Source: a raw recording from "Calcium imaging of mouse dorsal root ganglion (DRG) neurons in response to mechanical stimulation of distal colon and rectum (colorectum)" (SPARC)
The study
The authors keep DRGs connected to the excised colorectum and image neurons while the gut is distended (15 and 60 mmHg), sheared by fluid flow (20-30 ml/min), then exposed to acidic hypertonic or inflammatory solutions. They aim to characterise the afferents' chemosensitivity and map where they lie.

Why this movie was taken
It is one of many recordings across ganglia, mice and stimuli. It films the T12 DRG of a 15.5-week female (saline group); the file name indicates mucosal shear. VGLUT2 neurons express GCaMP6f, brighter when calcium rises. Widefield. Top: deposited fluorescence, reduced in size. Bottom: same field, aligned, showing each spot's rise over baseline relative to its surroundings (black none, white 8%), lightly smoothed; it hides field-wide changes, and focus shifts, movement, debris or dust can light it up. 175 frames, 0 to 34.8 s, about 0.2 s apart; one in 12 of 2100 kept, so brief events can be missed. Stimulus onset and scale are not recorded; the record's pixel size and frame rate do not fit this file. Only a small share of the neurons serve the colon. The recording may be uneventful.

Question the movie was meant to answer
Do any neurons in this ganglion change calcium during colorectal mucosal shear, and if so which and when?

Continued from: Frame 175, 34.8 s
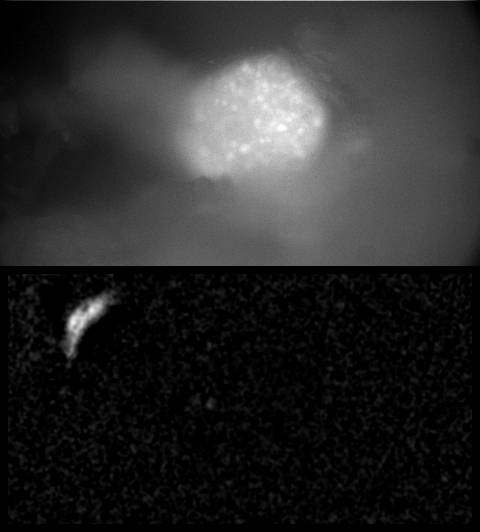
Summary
Each DRG neuron joins a peripheral ending to the spinal cord. In colonic afferents, mucosal shear may open mechanically gated channels; spikes invading the soma would admit calcium and brighten GCaMP6f until pumps and buffers clear it. Most somata here showed no detectable rise. Three neurons probably fired. A lower-middle neuron showed one prolonged rise: it appeared by 7.6 s, peaked at 14.0 s, and was gone by about 19.2 s, with no return. A left neuron gave nine brief transients at one site, one under way at 0.0 s, others peaking at about 2.6, 10.2, 15.0, 21.2, 24.4, 26.2 and 32.6 s, and the last rising at 34.6–34.8 s. Each rose within a few tenths of a second and usually halved in 0.4–0.8 s. A third neuron, about three soma widths to the left of the first, was active from 30.8 to 33.4 s, with a weak rise at 3.6–4.8 s. A smaller spot nearer the centre brightened at about 7–10 and 20–24.5 s but is too narrow to call a soma. All rises were only a few percent. Beside the ganglion, flexible material at the end of dim tissue, perhaps a root or nerve, swung outward at 5.8 s, stayed displaced through much of 9.6–18 s, and ended folded in as a crescent along the tissue's edge. The largest signal in the movie is therefore probably movement.

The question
The movie answers this partly. Three neurons plausibly change calcium: the lower-middle one (clearest at 13.4–14.2 s), the left one (clearest at 26.2 s) and the third (clearest at 32.6 s). The left one is the most secure as neuronal firing, because sharp rises and quick decays recur at the same site. Movement or focus is an unlikely cause for any of them: neighbouring somata do not change with them, and the displacement of the ganglion is far too small. Whether any responds to shear is not answered: onset is unrecorded and spontaneous firing looks the same. Three other recordings of this ganglion weaken a shear-specific reading. In one at the same depth, probably with distension, the lower-middle site again shows a long rise, and the left site shows brief transients in that and in two shear recordings at another depth. Nothing shows that any of the cells serves the colon. The silent somata do not exclude weak, missed or ganglion-wide responses.

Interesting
1. The neurons differ in timing, one sustained, one intermittent and one late. They could be different afferent classes, or some could be driven and others spontaneously active. The left cell's transients resemble those that follow single spikes in an L5 to S1 version of this preparation [PMC6513768], and it fires under both stimuli, so spontaneous firing is a fair guess; colorectal mucosal afferents are generally silent at rest [PMC6288476]. I am fairly confident of the patterns, not of the cause. Repeating shear with logged onsets and unstimulated controls, analysing all 2100 frames and tracing the cells from the colon would test this.

2. The lower-middle neuron's long rise overlaps the outward displacement of the adjacent material, and both ease after 14 s. Gut flow or traction could drive both, or traction could excite the axon directly. My confidence is low: brief swings at 5.8 and 17 s brought little or no matching rise, and in the probable distension recording a long rise at this site did not follow the motion. Tugging the nerve without shear, while imaging a calcium-insensitive reference label, would separate these.

3. The left cell's transient at 32.6 s coincides with the third neuron's peak, and those at 10.2 and 15.0 s fall within the lower-middle neuron's long rise. Shared input or cross-excitation, proposed between neurons in sensory ganglia [PMC4549732], could cause this. Confidence is very low, since the left cell fires alone in most of its transients. Correlating full-rate traces across trials, then blocking gap junctions or purinergic signalling, would test it.

